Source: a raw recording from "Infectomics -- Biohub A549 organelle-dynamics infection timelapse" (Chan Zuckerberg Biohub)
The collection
Live human A549 lung adenocarcinoma cells with fluorescent reporters are filmed by light-sheet and label-free microscopy to follow organelles during infection. With this marker there are 45 dengue fields (five wells) and 9 uninfected fields (one well).
This movie: one field given dengue virus at MOI 5. Left: fluorescence, green = SEC61B (endoplasmic reticulum), magenta = pAL40 (viral infection reporter). From general knowledge, not the record, such sensors are anchored in the ER and move into the nucleus once cut by the viral protease. Right: label-free phase of the same field, one plane. 67 frames, 30 min apart, from 3 h to 36 h after infection, taking the archive's 'hours post perturbation' as the first frame; 0.227 µm per pixel. Fluorescence is a projection that may not span the cells' depth, shown with gamma 0.7 and fixed contrast; the brightest parts can saturate. Bleaching, drift and focus are uncorrected. Fields of one well can overlap. The field was not chosen for what it shows and may be uneventful.

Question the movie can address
Do the reporter's distribution and brightness, the ER signal, and cell shape and number change over this period, and if so when and in which cells?

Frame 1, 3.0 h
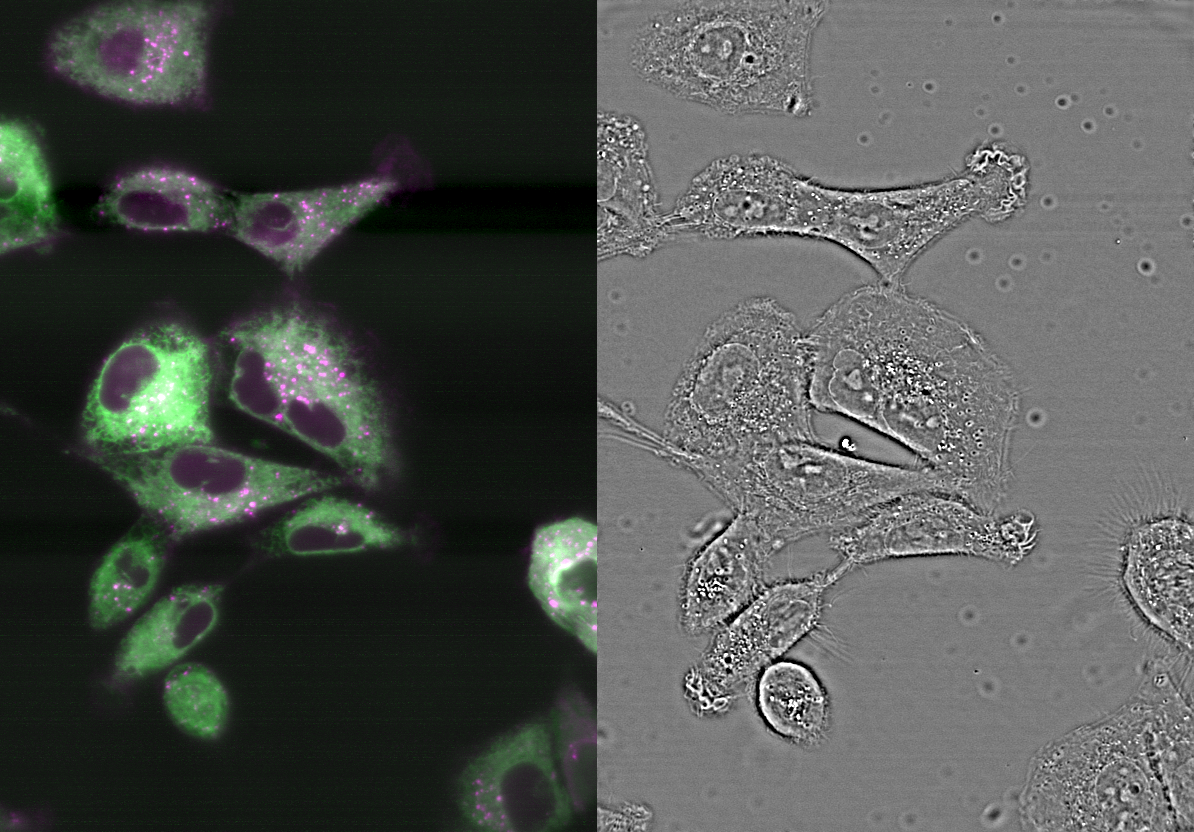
These A549 lung carcinoma cells carry SEC61B, a subunit of the translocon that feeds new proteins into the ER, so its signal maps that organelle. The ER is continuous with the nuclear envelope, and here it forms a rim around each nucleus, a dense perinuclear mass and a looser peripheral network, clearest in the brightest cell of the central cluster. Expression differs several-fold between cells. Dengue virus enters by endocytosis, translates its polyprotein at the ER and remodels those membranes for replication. If pAL40 works like similar sensors (PMC9640912), the viral NS2B-3 protease will cut it from the ER and it will enter the nucleus.

At 3 h, I see no convincing sign of cleavage. pAL40 forms a cytoplasmic haze that follows SEC61B, including a rim around many nuclei, as an uncut ER-anchored sensor should. Bright puncta lie over it, probably lysosomes or reporter aggregates rather than viral structures, since uninfected fields show them too. Nuclei hold only a weak, even signal, which could be background or a little free reporter, and sets the baseline for later comparison. That fits the biology, since little protease should have accumulated yet.

The cells look healthy in phase: most are spread, with distinct nucleoli, and some have ruffled edges or fine adhesion fibres. One large cell appears binucleate, and one small cell is rounded, perhaps loosely attached or near division.

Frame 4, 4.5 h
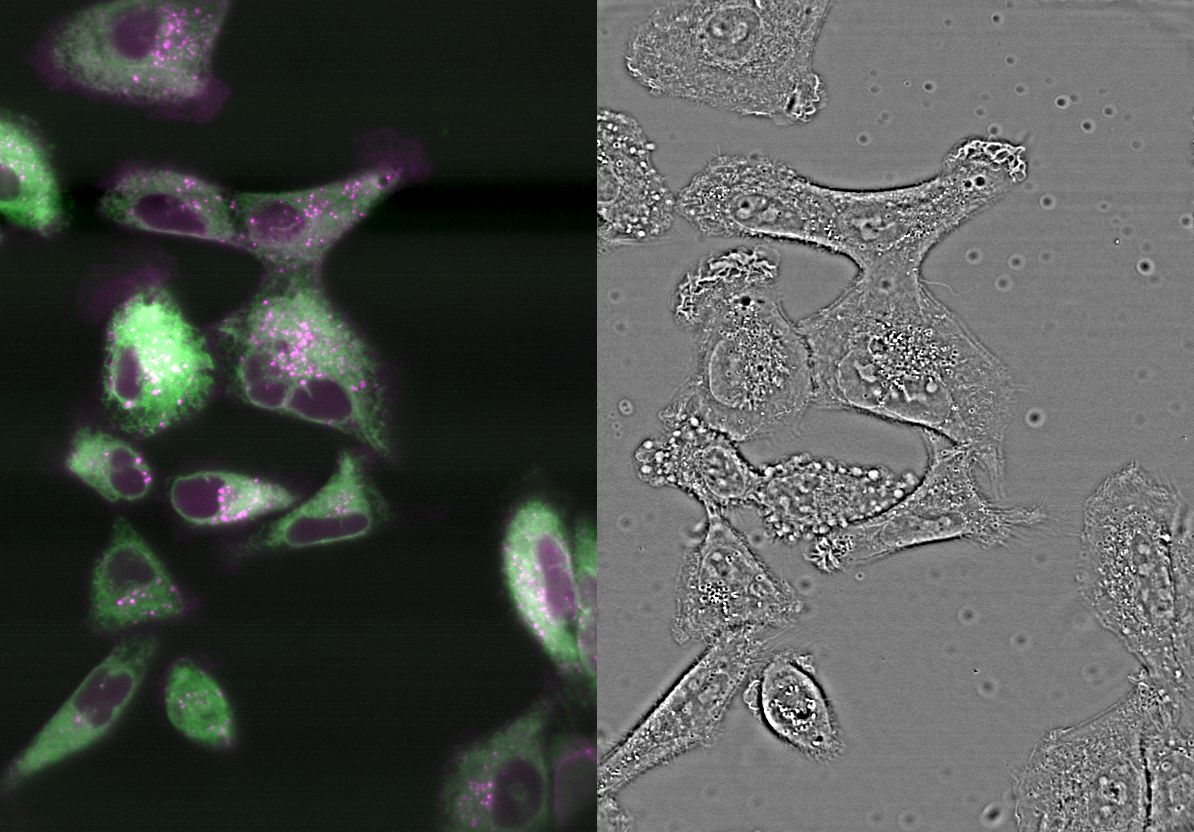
The cell below the bright one in the central cluster completes mitosis, so early exposure to virus has not stopped division here. It rounds up by 3.5 h, with ER-poor spaces probably holding spindle and chromosomes; two small daughters are present by 4.0 h, each with a SEC61B rim around its nucleus. Both inherit pAL40 puncta, and they lengthen and respread by 4.5 h. Their surface blebs probably reflect cortical remodelling after division, not virus-induced death. The pair at the edge of the field also blebs and then flattens, perhaps after its own division.

Elsewhere, cells migrate: the bright cell forms a large ruffle on its opposite side by 4.0 h. Faint pAL40 haze fills several ruffles that contain little SEC61B, so some of this signal is probably not ER-anchored.

Nuclear pAL40 does not clearly rise in any cell, so protease activity remains undetected. The small rounded cell lengthens and extends small ruffles without dividing.

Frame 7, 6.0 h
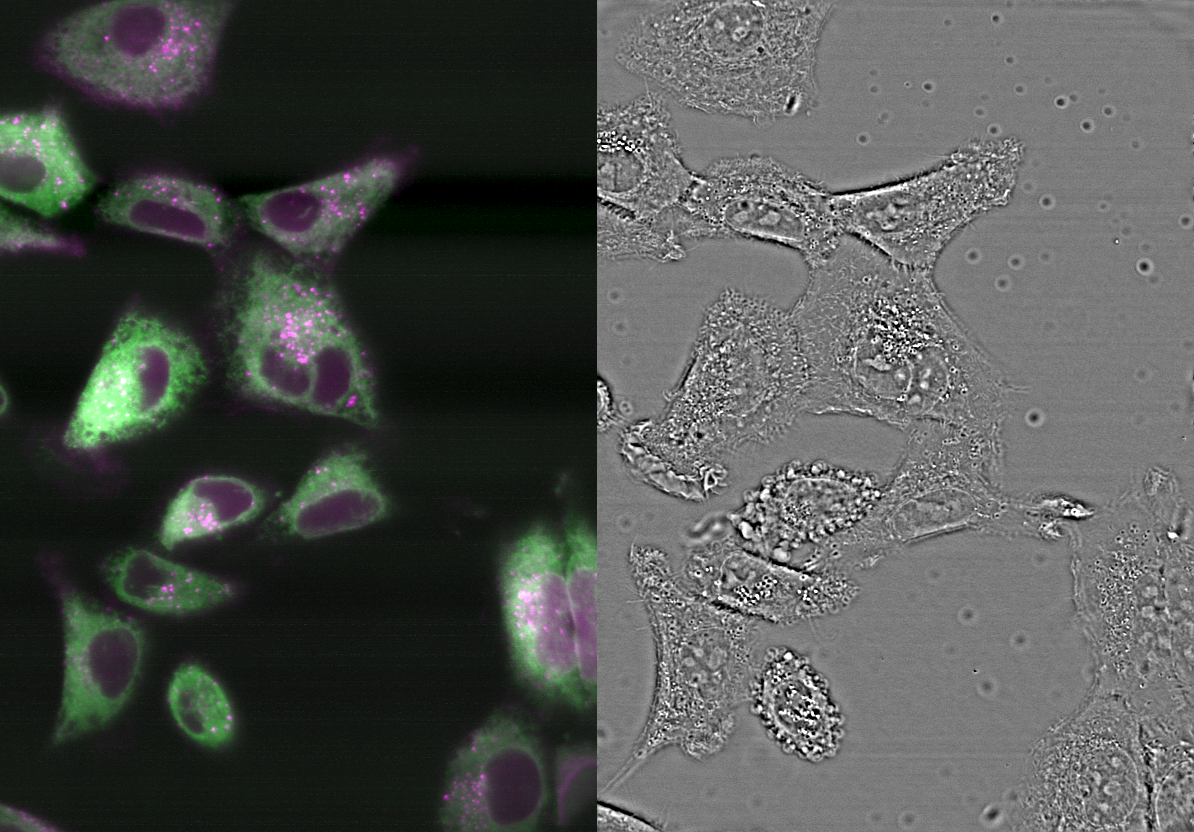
The bright central cell reverses its polarity. Its ruffle persists at 5.0 h, is gone by 5.5 h, and a new one forms on the opposite side by 6.0 h. The dense perinuclear ER swings around the nucleus to face this new front, probably as the cytoskeleton reorients, so this redistribution of SEC61B reflects migration rather than viral remodelling.

One daughter crawls out of the field; its sister stays compact and blebs strongly at 6.0 h. Two hours is long for post-mitotic blebbing alone, so my earlier explanation weakens for this cell: poor respreading or stress are alternatives. The small rounded cell, smooth at 5.5 h, also blebs by 6.0 h. Both keep an intact SEC61B nuclear rim, so neither looks dead.

Nuclear pAL40 still shows no convincing rise. It looks stronger in the crowded pair opposite, but their cytoplasmic signals are bright too, so cell thickness or overlap could explain it. The puncta persist, with no sign yet of protease release.

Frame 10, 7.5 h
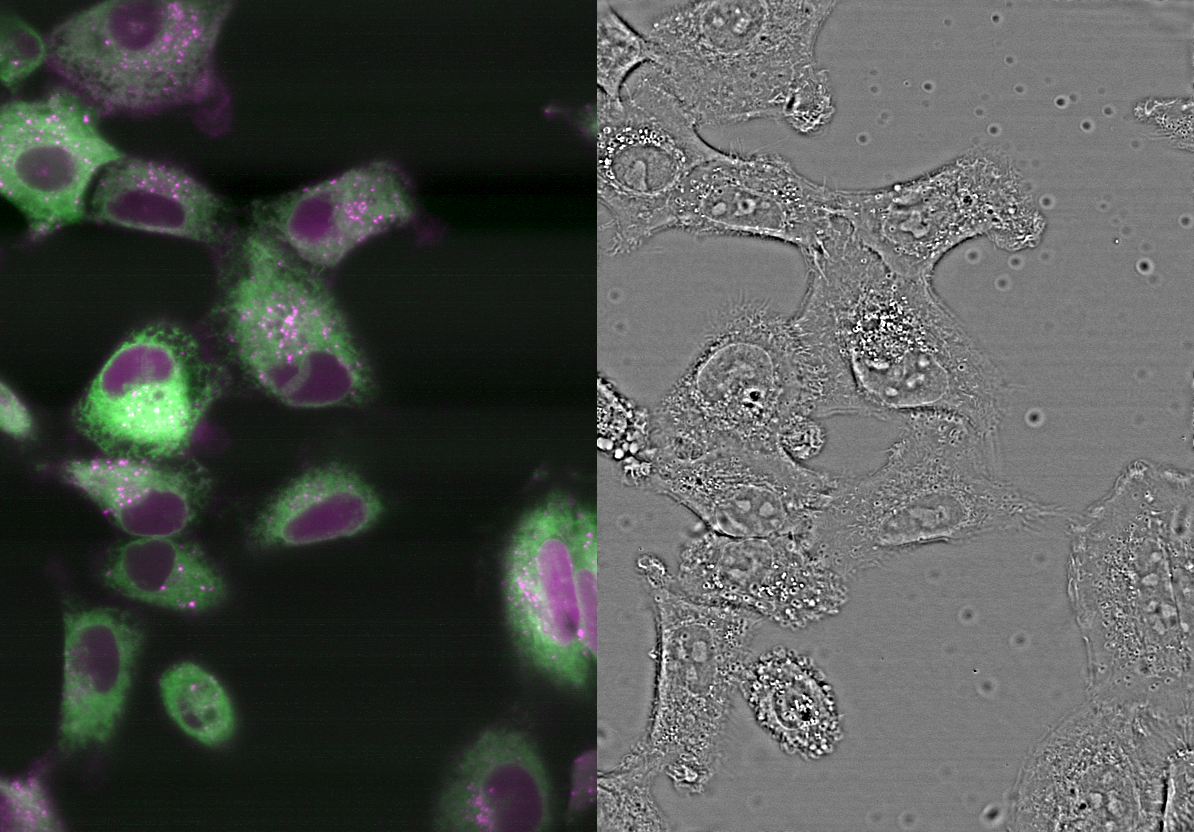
The blebbing daughter recovers, so its prolonged blebbing was reversible. It still blebs at 6.5 h, respreads with blebs left at one end by 7.0 h, and by 7.5 h is flat with clear nucleoli and an intact SEC61B rim. Slow re-adhesion, probably on crowded ground, now fits better than lasting damage. The small rounded cell smooths by 6.5 h and blebs again by 7.5 h, as if its cortical contractility fluctuates.

The bright cell withdraws its front and rounds somewhat, with a small ruffle on another side. Its dense ER stays beside the nucleus while the peripheral network remains reticular, consistent with shape change rather than viral remodelling. In the binucleate cell the two nuclei, well apart at 3 h, now press together and begin to overlap, so only an ER-lined cleft marks where they meet; its crowded puncta lie against them, probably organelles gathered near the cell centre.

Nuclear pAL40 stands out more in the bright cell and in one of the edge pair. Early cleavage is possible, but both nuclei have also changed shape, so thickness could explain it; a sustained rise would be stronger evidence.

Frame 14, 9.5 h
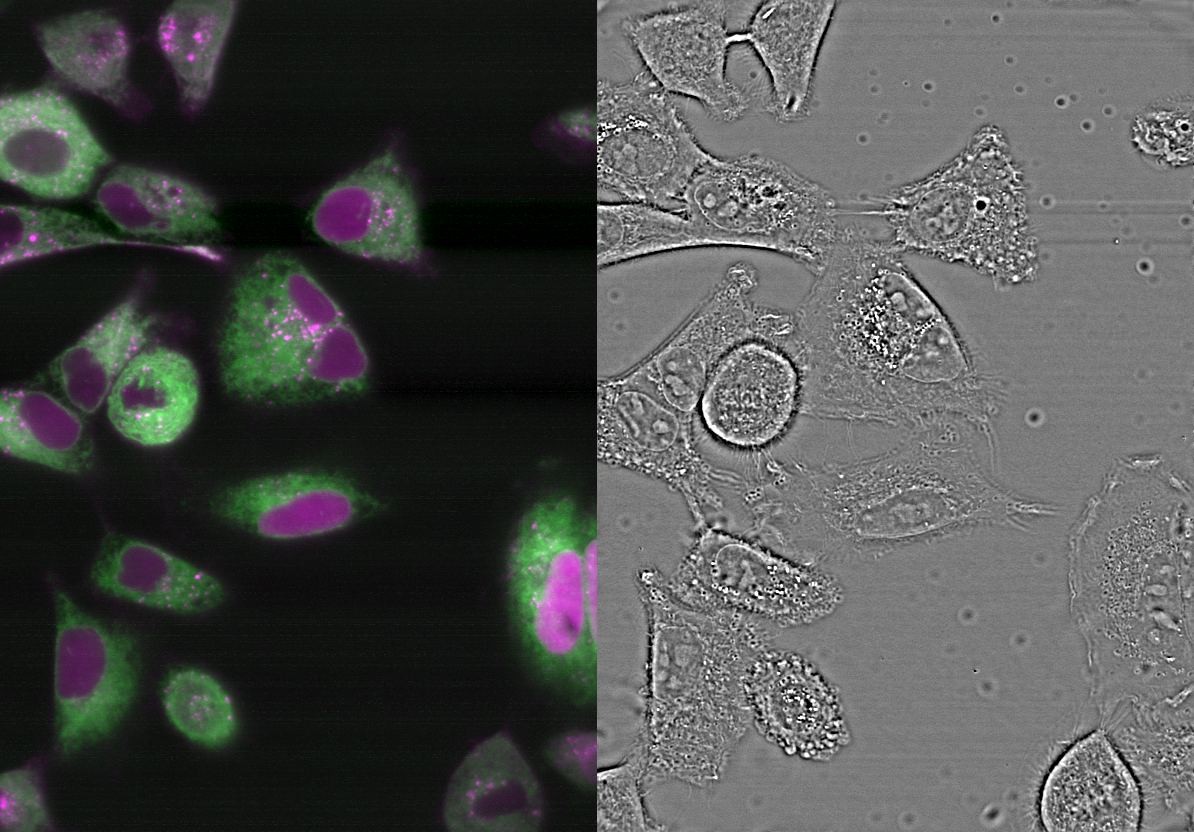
Reporter is now leaving the ER and accumulating in nuclei. Nuclear pAL40 climbs over successive frames in the edge pair, in the elongated cell right of the central cluster, where it doubles between 7.0 and 9.0 h, and in the fan-shaped cell near the top, while the bright-ER cell at the opposite edge stays dim. Cytoplasmic pAL40 meanwhile falls relative to SEC61B, from about 0.68 at 6.0 h to 0.57 at 9.0 h. Thickness cannot move signal between compartments, and two uninfected fields show neither change, so cleavage by the viral protease is the likeliest cause. In U2OS cells with a similar sensor, translocation also begins near 8 h (PMC9640912).

Division continues. The large upper cell is round at 9.0 h and forms two daughters joined by a bridge by 9.5 h. The bright central cell, whose nuclear pAL40 rose by 9.0 h, then rounds up, loses its SEC61B nuclear rim and wraps ER around a probable spindle region. Its nuclear pAL40 concentration drops, as expected when the envelope opens and soluble reporter disperses. A lower edge cell also rounds, perhaps entering mitosis.

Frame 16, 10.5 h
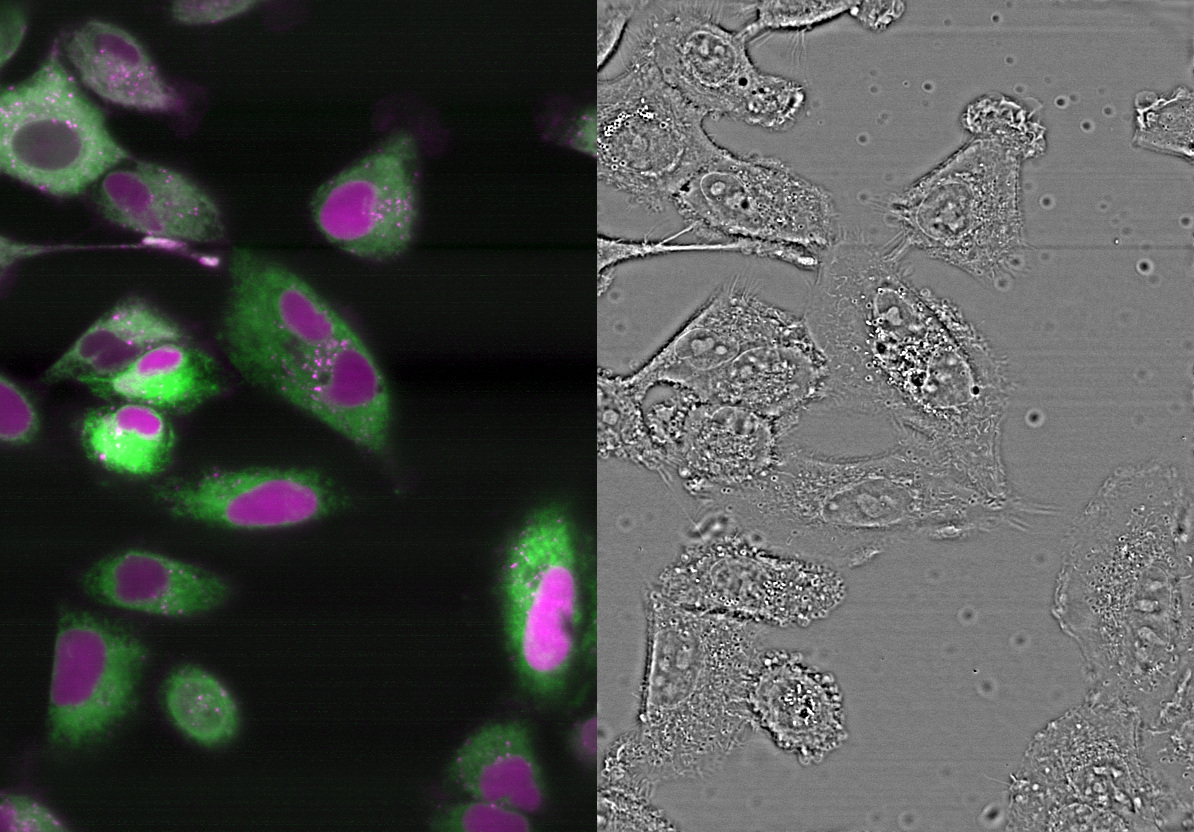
The bright central cell finishes mitosis, and its daughters rapidly refill their nuclei with reporter. By 10.0 h SEC61B surrounds two small nuclei that already hold pAL40, and by 10.5 h both are much brighter. Resealed envelopes and restored nuclear import explain this better than a new burst of cleavage, supporting the idea that the mother already contained soluble, nuclear-targeted reporter. Their compactness probably exaggerates both signals, including the intense SEC61B, so that need not mean ER expansion by virus.

The lower edge cell was indeed in mitosis: it yields two daughters by 10.0 h, and pAL40 fills their nuclei by 10.5 h. Reporter-positive cells can therefore still divide.

Nuclear pAL40 also strengthens in the fan-shaped cell above the binucleate one and stays very bright in the edge cell, while the broad upper-edge cell keeps a dim nucleus despite abundant SEC61B. This difference could reflect uneven infection or reporter expression. The small rounded cell still blebs without a clear nuclear rise.

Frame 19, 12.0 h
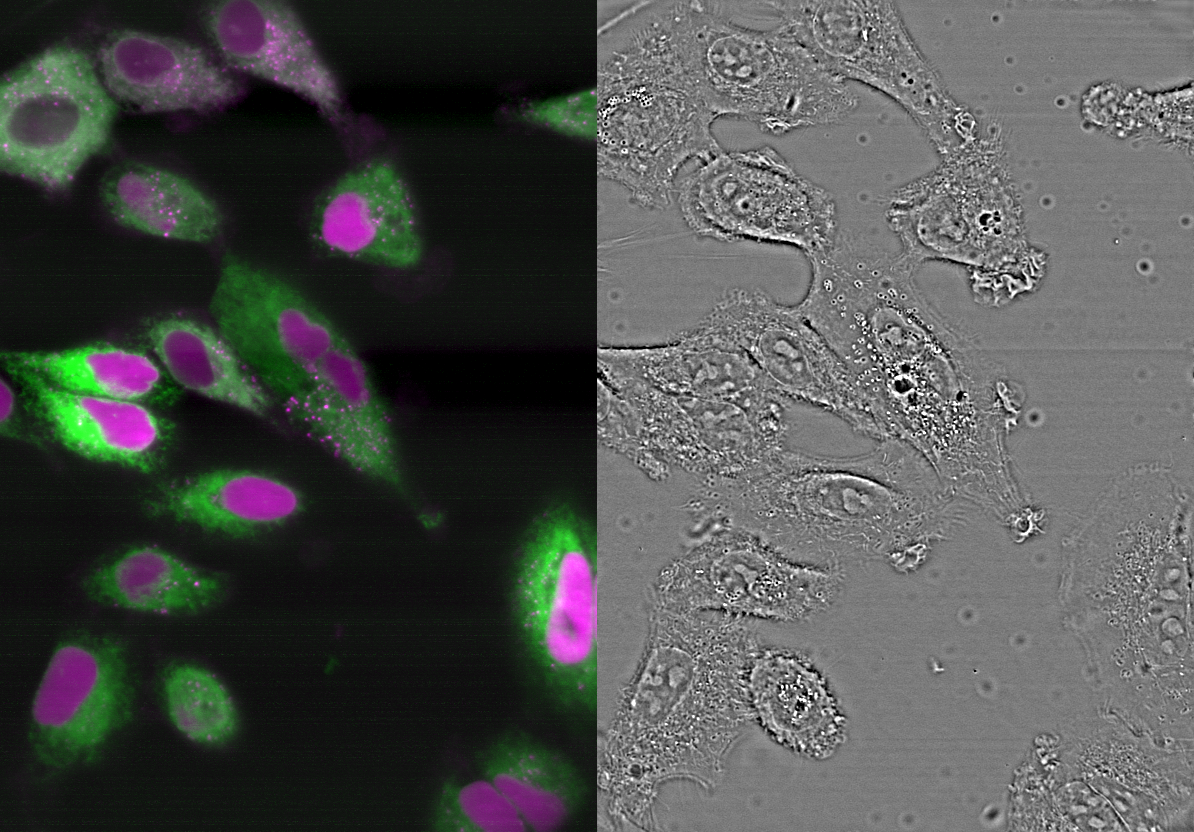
The bright cell's two daughters keep accumulating reporter as they respread. Between 10.5 and 12.0 h their reporter-filled nuclear area grows about 2.5-fold while the peak signal still rises, with almost no saturation, so compactness alone, which I stressed earlier, cannot explain the brightness. Continued import is likely, with or without new cleavage. Across the field, cytoplasmic pAL40 has thinned to about 0.43 of SEC61B, from 0.57 at 9.0 h, so reporter keeps leaving the ER as nuclei fill. SEC61B again forms a dense mass beside each nucleus and a reticular periphery, the normal rebuilding of an interphase ER.

Reporter-positive cells still move actively. The fan-shaped cell swaps its ruffle between opposite ends every 30 min, as if two fronts compete, while its nucleus stays bright. In the binucleate cell the nuclei draw together and pAL40 puncta shift from between them into the tail, probably organelles carried by the cytoskeleton. A neighbour's long thin process disappears between 11.5 and 12.0 h, probably by retraction.

The broad upper-edge cell and small rounded cell still show no clear nuclear rise, so the response remains uneven. I see no death.

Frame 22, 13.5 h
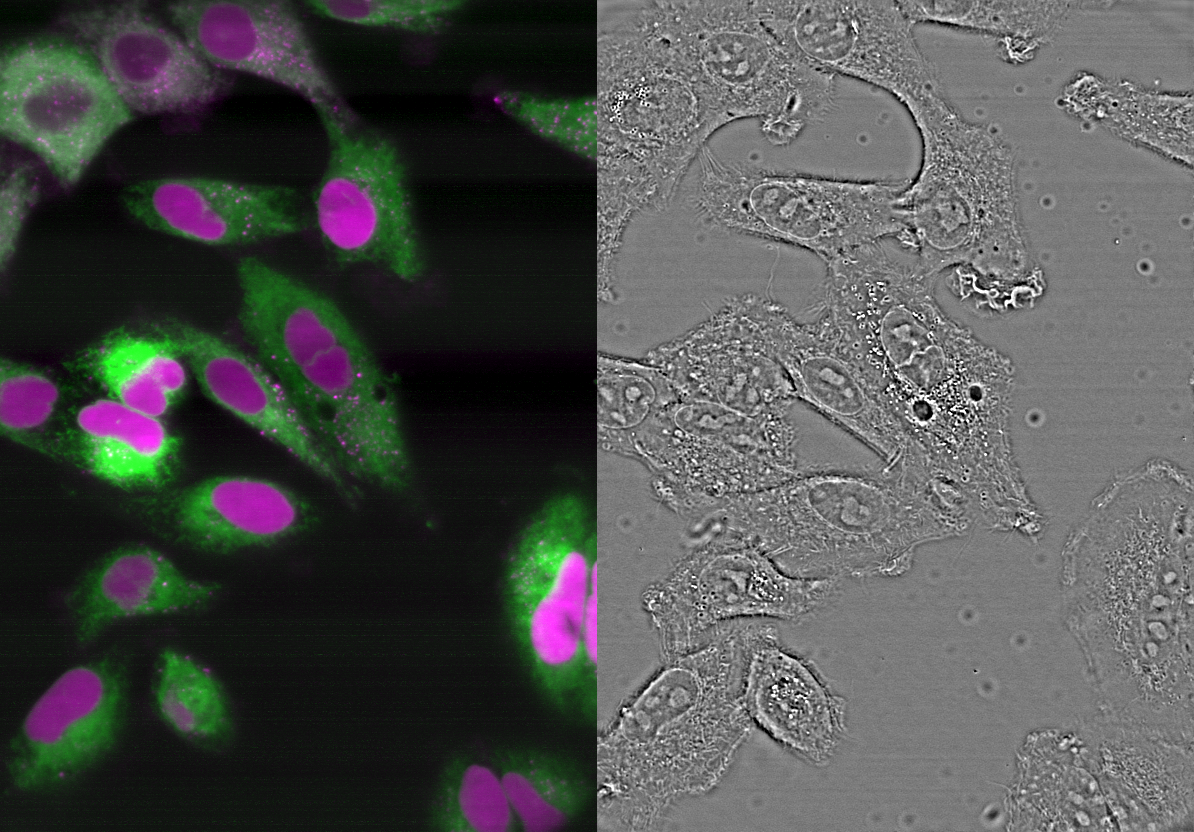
Another cell now joins those with reporter-filled nuclei: the compact oval cell beside the fan-shaped one. Its nuclear pAL40 climbs from a faint, granular signal at 12.0 h to a bright, evenly filled nucleus by 13.5 h, as it lengthens and flattens. Flattening should thin the nucleus, so greater thickness explains this poorly. Protease release and nuclear import are probable, although spreading may also bring the nucleus into the imaged depth and clear overlying ER.

The bright daughters' nuclei become bent and lobed beside their dense SEC61B masses, and the lower daughter's mass swings around its nucleus by 13.5 h. Cytoskeletal forces and crowding probably drive this; viral ER remodelling remains possible but unproven.

In the binucleate cell the nuclei press together along an ER-lined border, while two round bodies, probably fluid-filled vacuoles, exclude SEC61B. The small cell alternates between smooth and blebbed without dying, and the broad upper-edge cell's nucleus stays dim.

